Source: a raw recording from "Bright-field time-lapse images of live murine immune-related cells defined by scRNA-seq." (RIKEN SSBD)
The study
The depositors filmed single live mouse cells, then isolated each with an automated cell picker and profiled it by single-cell RNA sequencing, which gave its type. One set covers three cell lines (T cell, leukemia, hematopoietic progenitor), the other primary blood CD4+ T, CD8+ T and B cells.

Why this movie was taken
It is one of many recordings linking a cell's bright-field appearance to its sequenced type, and was not chosen for any event. This cell was assigned to the hematopoietic progenitor line; the lines were apparently imaged as a mixture (inferred from the file name). Greyscale transmitted light, 20x, one focal plane, no marker: brightness is optical contrast and depends on focus. 30 frames, 1 min apart, 0 to 29 min. Field 32 x 32 µm, enlarged 4x to 0.08 µm per pixel, fixed contrast, no frames dropped or averaged. The crop appears re-centred on the cell each frame (inferred), so travel cannot be read and neighbours or debris may shift. Any other cell in view is of unknown type. No treatment or stimulus is recorded; medium, temperature and substrate are unknown.

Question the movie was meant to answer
What do the shape, outline and internal texture of this cell look like over 29 min, and do they change?

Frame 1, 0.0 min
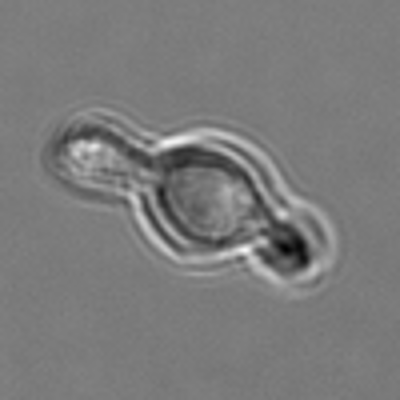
The subject is a single mouse hematopoietic progenitor-line cell, identified by its later transcriptome rather than by anything visible here. In cells of this kind, a thin actomyosin cortex under the membrane sets the shape. Even cortical tension rounds the cell up. Local actin polymerization pushes out protrusions, while contraction can drive cytoplasm into blebs or pull in a rear tail (uropod). A large nucleus usually fills much of the body and resists deformation. With no recorded stimulus, the recording probes how stable this unprovoked shape and texture are over half an hour.

The cell is far from round at the start, so its cortex is probably under uneven tension, as in a polarized or actively deforming cell. A body about 8 by 6 µm within its dark rim carries a broad lobe at one end and a smaller knob at the other, each joined at a narrowed neck, spanning over 20 µm in all. The smooth, rounded interior of the body is probably the nucleus, whereas the lobe holds granular material, likely cytoplasm with vesicles and organelles. The compact, dark knob could be a uropod, a bleb or an attached fragment. The lobe is brighter than the background and the knob much darker, so the two ends may lie at different heights relative to focus. One frame cannot show which end leads, or whether the lobe is extending or retracting.

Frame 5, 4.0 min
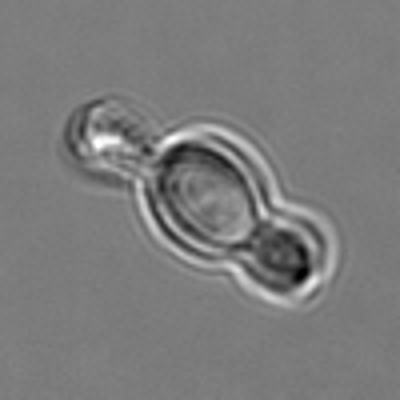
The cell is redistributing its contents along its long axis: the smaller knob grows and broadens its junction with the body, while the body stretches and shifts about 1 µm toward the granular lobe, which shortens and bunches up. Most of this happens after the first minute, overall length hardly changes, and the cell turns by roughly 8°. Cortical contraction around the body and lobe could push cytoplasm into the knob, though actin-driven growth of the knob could look similar. The knob's wider, continuous base and emerging internal texture make an attached fragment less likely than the first note allowed, although focus also shifts there around 2 min.

The body was already slightly oval and becomes more so, from about 8 by 6 µm to 9 by 5.7 µm within its dark rim, mainly by lengthening toward the lobe. If its smooth interior is the nucleus, it is stretching along the axis more than it is being squeezed from the sides; its fine concentric rings may be diffraction rather than structure. The granular lobe could be a uropod, where migrating leukocytes commonly gather organelles, with the knob as the front. Because travel is hidden, this polarity remains a guess.

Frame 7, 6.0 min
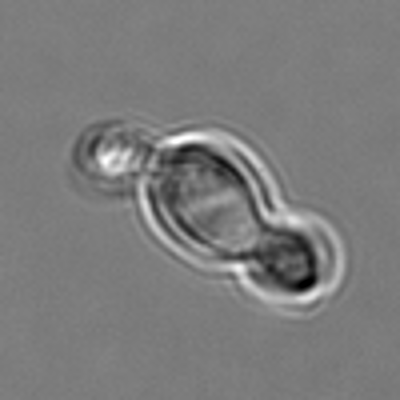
The cell keeps drawing in its granular lobe: over two minutes the lobe becomes smaller and rounder, sits closer to the body on a shorter neck, and swings slightly about its base. The body edges a little further toward it. The lobe's brightest granular material gathers into one compact patch. This fits a contracting uropod with organelles packed inside, though the rings around the lobe suggest it has also moved out of focus, so its lost volume is uncertain. The knob gains little by comparison and its neck no longer widens, so its earlier growth has slowed.

Inside the body, a pale transverse band, only hinted at before, becomes distinct at 5 min and persists, while the concentric rings fade. If this smooth interior is the nucleus, the band could be a fold or groove. However, the oval keeps its size as the band appears, so squeezing is not evident, and a change in focus could equally reveal it. A metaphase plate is less likely, since mitotic cells usually round up and this one stays elongated.

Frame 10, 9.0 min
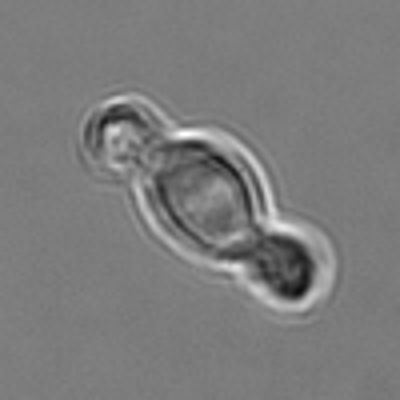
The cell turns as a unit by about 9° between 8 and 9 min, after barely turning in the minute before, and its granular lobe stops drawing in. The lobe swings into line with the long axis, and by 9 min it has a defined edge with a darker cap around the granules. Its bright core fades from 7 min while the body and knob keep much the same contrast, so this end is probably changing height and returning toward focus. Some of the shrinkage described earlier was therefore probably optical, and a steadily contracting uropod is now less well supported. Some cytoplasm may also flow back through the lobe's neck, but overall length and the body's position along the axis hold steady.

At the knob's neck a dark wedge, likely cytoplasm, appears beyond a clearer curved boundary of the smooth interior between 8 and 9 min. The probable nucleus may have recoiled from the narrowing, but the body's dark rim keeps its size, so tilt may explain much of this. Its pale band blurs into a patch, consistent with a relaxing fold but also with changing focus. The knob becomes smoother and loses its dark corner by 9 min, without clear growth.

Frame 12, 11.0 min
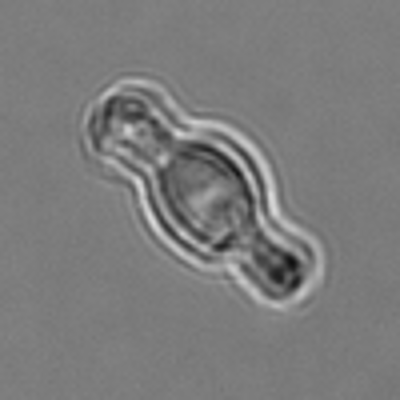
The cell now looks like a nearly symmetric dumbbell, with a central body and a granule-bearing lobe at each end, and it turns another 5° or so. The body, probably carrying the nucleus, begins to shift back along the axis away from the original lobe, giving that lobe more room. By 11 min the lobe's granules spread from the tip down a wide neck to the body, so cytoplasm may be continuous between the two. The opposite knob becomes narrower, and several dark granules stand out near its tip from 10 min. Uneven cortical contraction could move cytoplasm back from knob to lobe. However, the fringes multiply around the whole outline between 10 and 11 min, and body and lobe both appear wider at once, so a focus change explains part of this apparent reopening.

Granules at both ends weaken the earlier guess that the first lobe is a uropod and the knob a front; no stable polarity is evident. The dark wedge by the knob's neck shrinks to a small patch, and the pale band across the probable nucleus sharpens again. The recoil and relaxing fold suggested at 9 min are therefore uncertain, since both features may follow focus or tilt.

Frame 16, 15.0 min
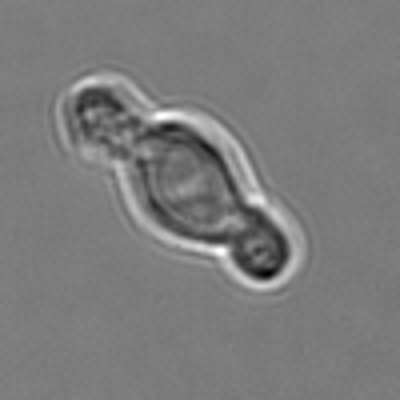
The cell's two ends trade optical character while its dumbbell shape and overall length hold. The lobe darkens markedly by 13 min as the knob loses most of its dark contrast, yet the body's average brightness barely changes. The ends are therefore probably shifting to new heights, one up and one down, although the outer fringes show that focus also changes around 13 to 14 min. The long axis swings a further 7 to 8° by 12 min, then reverses and turns back about 13° by 15 min, as a loosely held cell might. The knob looks shorter and rounder, with a tight neck and a dark edge again at 15 min. Cortical contraction could be drawing it in, but its contrast follows focus or height too closely to tell. The lobe stays granular and broadly connected, with no steady growth that would mark it as a front.

Within the body, the smooth oval separates from the cell edge. From 13 min a paler margin lies beside it, and by 14 to 15 min mottled material fills the space toward the knob. This supports a nucleus surrounded by cytoplasm, although focus or cell height helps reveal it. The pale band shrinks to a spot at 13 min, is diffuse at 14 min and returns by 15 min, which makes progressive folding unlikely.

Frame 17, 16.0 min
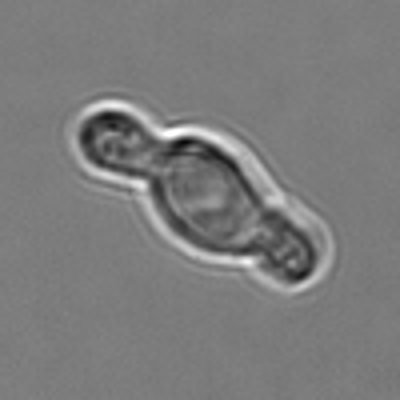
The cell seems to rock and turn more than it remodels. Within one minute its two ends exchange appearance: the lobe goes from ragged and granular to smooth and dark-edged, while the knob loses its even dark rim and shows clumped granules. The body's own fringes hardly change, so focus drift alone fits poorly. Opposite changes at the ends around a steady middle suggest a seesaw tilt, with one end rising as the other sinks. The long axis also swings by about 7°, continuing the reversed turn that began after 12 min, while overall length holds, as expected if the cell is only loosely attached.

Some real reshaping may accompany this, since the knob looks longer and its neck less pinched. The rounding seen at 15 min was therefore either brief or partly optical. The smooth oval, probably the nucleus, keeps its shape and pale band through the tilt, so the band is probably a real internal feature. A pale pocket, likely cytoplasm, now separates the oval from the cell edge at the lobe-side shoulder.

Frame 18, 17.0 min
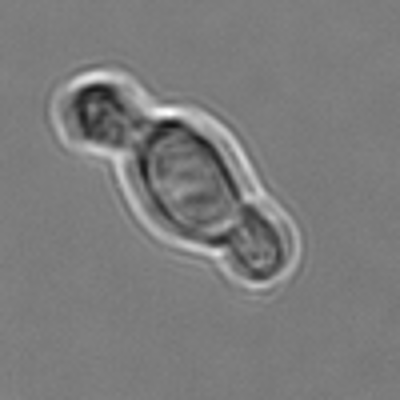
The cell swings back: its long axis reverses by about 9°, more than undoing the previous minute's turn, while its dumbbell shape and overall length hold. This back-and-forth wobble fits a loosely held cell moved passively better than one crawling with a fixed front. Its tilt also seems to rock back in part. The lobe loses its smooth, dark edge and again shows ragged granules inside a broad pale margin, whereas the knob regains a more continuous rim. The reversal is incomplete, since the lobe's interior has darkened and the knob's has become paler rather than returning to its look at 15 min.

The body and the lobe's neck look narrower, but their outer fringes stay about as far apart, so squeezing by the cortex is not needed to explain this. The probable nucleus remains a smooth oval inside a sharper dark boundary, and the pale pocket at its lobe-side shoulder is no longer distinct. Its pale band is now one of several faint transverse stripes, which weakens the single-fold reading: they could be shallow wrinkles, uneven chromatin or partly diffraction.

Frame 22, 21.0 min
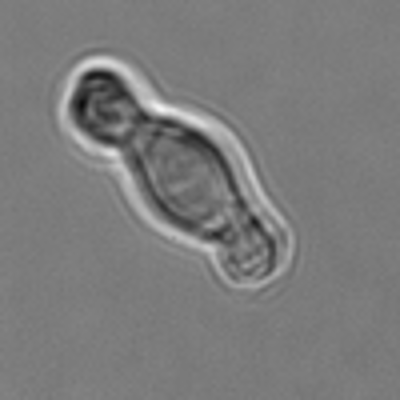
The cell tips again between 18 and 19 min, but this time it stays near the new position. The lobe changes from loose granules in a broad pale margin to a compact, smooth, dark-edged bulb through 21 min, while the knob gradually loses its even rim and shows coarse granules. These opposite changes again favour tilt over focus drift, and the lobe's apparent compaction need not be contraction. Turning has nearly stopped, at only a few degrees, so the cell may have settled or gained a firmer contact.

The body's lobe-side shoulder also tapers, making a spindle whose neck runs smoothly into the lobe. Cytoplasm probably occupies the paler space now visible between the lobe and the smooth oval, the probable nucleus, though tilt could have exposed it. The oval keeps its shape while its stripes fade to one weak streak. I called the pale band a real internal feature at 16 min; its fading makes fixed nuclear structure less certain.

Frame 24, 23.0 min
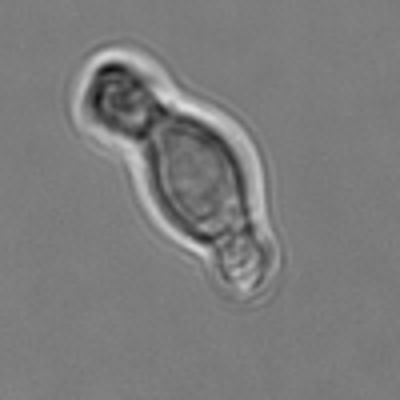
The cell turns again, by about 8° between 22 and 23 min after almost none in the previous minute, so the firmer contact I suggested at 21 min was temporary or never formed. The cell also becomes more bent: the body lies further off the line joining its two ends, so some flexing accompanies passive rotation.

The lobe's neck becomes more sharply marked, with a dark notch on one side at 22 min and dark edges on both sides by 23 min. It stays nearly 4 µm wide between its edges, so cortical tightening is not evident, and bending or tilt can account for the sharper look. The smooth oval, probably the nucleus, now reaches closer to the neck, leaving less of the pale cytoplasmic space between it and the lobe. Its weak streak dissolves into faint mottling, further weakening the case for a fixed fold. The knob loses its remaining dark side and gains a bright tip while the lobe stays dark-edged, consistent with continued tilt rather than a new protrusion.

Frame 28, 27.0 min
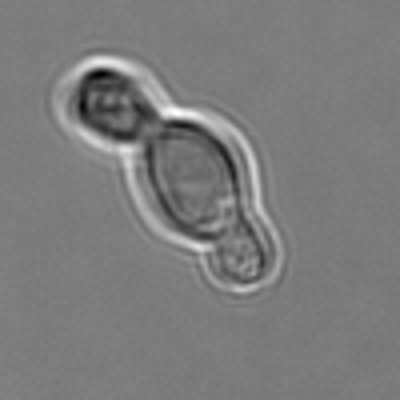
The cell separates its central body more distinctly from both end lobes while total length falls only a few percent. The original lobe's neck looks briefly smoother at 24 min, then notches progressively on both sides through 27 min as the lobe leans over and the body's shoulder broadens. Local cortical tightening is now better supported than at 23 min, though bending adds to the look. Cytokinesis is possible but unsupported, since no second nucleus is evident in the lobe.

The opposite knob changes from coarse and bright-tipped to rounded, with finer granules and a continuous rim by 25 min. The lobe shows no matching reversal, so simple seesaw tilt explains this poorly; the knob probably rounded up or came into better focus. The whole cell turns only a few degrees.

The probable nucleus stays a smooth oval abutting the lobe's neck, perhaps too wide to enter. Its curved stripes peak at 25 min and nearly vanish by 26, too fleeting for a fixed fold.

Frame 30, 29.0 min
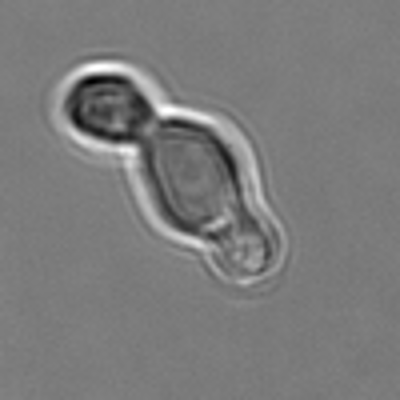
The cell keeps its three-part shape to the end, while the lobe bends further over at its neck. The lobe's own axis swings by more than 10° relative to the body between 27 and 29 min, but the lobe is no longer or wider than before, so it is pivoting rather than filling. Its neck stays notched on both sides at about 2.5 µm, with a narrow paler bridge, and does not narrow further. Cortical tension may hold this constriction. No separation is visible, so cytokinesis gains no support.

The knob's rim fades on one side and its granules merge into a pale patch by 29 min, so the rounding I suggested at 27 min was brief or partly optical. The probable nucleus keeps its size. Its transverse streak gives way to faint concentric rings, again favouring diffraction over a fold.

Over 29 min, the cell turned back and forth, tilted and flexed without rounding up, dividing or showing a sustained front. The lobe ended dark where it began bright, and the knob pale where it began dark. Its dumbbell form is durable, whereas much of its changing texture follows focus and tilt.

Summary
This hematopoietic progenitor-line cell keeps one body plan for 29 min: a central body with a smooth oval, probably the nucleus, between two narrow-necked ends holding granules, likely organelles. Uniform cortical tension would round it up, so locally contracted necks or an internal scaffold such as microtubules may hold this form; no molecule was labelled. Between 0 and 4 min the body stretched from about 8 by 6 to 9 by 5.7 µm and shifted toward the granular lobe as the knob grew. After 9 min it moved back along the axis, away from the lobe. The lobe, bright until about 7 min, had turned dark by 17 min, while the knob lost its dark contrast and the body's brightness barely changed. The cell therefore probably tilted end for end, with brief rocking at 15 to 19 min. Its long axis swung back and forth: about 28° one way by 12 min, 20° back by 16 min, then about 9° the first way again at 17 min. The axis jumped about 8° at 23 min, and from 25 to 27 min the lobe's neck narrowed by about a third, to 2.6 µm. The lobe then bent over without separating. The cell showed no sustained front, rounding or division.

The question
The movie answers partly. Shape and outline are clear: an elongated, three-part cell, over 20 µm long and more than twice as long as wide in every frame. The outline changes little: total length stays within several percent, the body stretches early (0 to 4 min), and the neck notches and bends late (25 to 29 min). Another cell assigned to the same line in this dataset switched between lobed and round within minutes, and two more stayed nearly round, so this persistent dumbbell is not the line's only behaviour. The internal texture is a smooth oval with coarser granules at both ends. Its changes are poorly resolved, because stripes, rings and dark rims come and go with focus and tilt. One focal plane cannot separate volume change from height, and crawling is hidden by re-centring.

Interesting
1. The lobe's neck acts like a hinge, notched but bridged at 29 min. It could be a local cortical ring, an incomplete or late cytokinetic link, or the junction with an attached fragment. The notching is fairly certain, the cause is not. A membrane dye, a DNA stain and tagged myosin or septin would discriminate, and photobleaching a cytoplasmic dye would test continuity. If the lobe were a separate cell, the transcriptome could be mixed.

2. Both ends carry granules and neither leads, and the outline is far steadier than that of the actively remodelling cell. This cell may lack stable polarity, hold competing ends, or be quiescent or unhealthy and moved passively. Confidence is low to moderate. Uncropped tracking with actin and uropod markers would test it, and a viability dye would exclude early death.

3. The smooth oval travelled roughly 2 µm along the axis, toward the lobe and back, but never entered either end. The nucleus may slide and stretch yet be too wide for the necks. Confidence is moderate for the movement and low for the mechanism. DNA-labelled z-stacks with and without blebbistatin would test it.

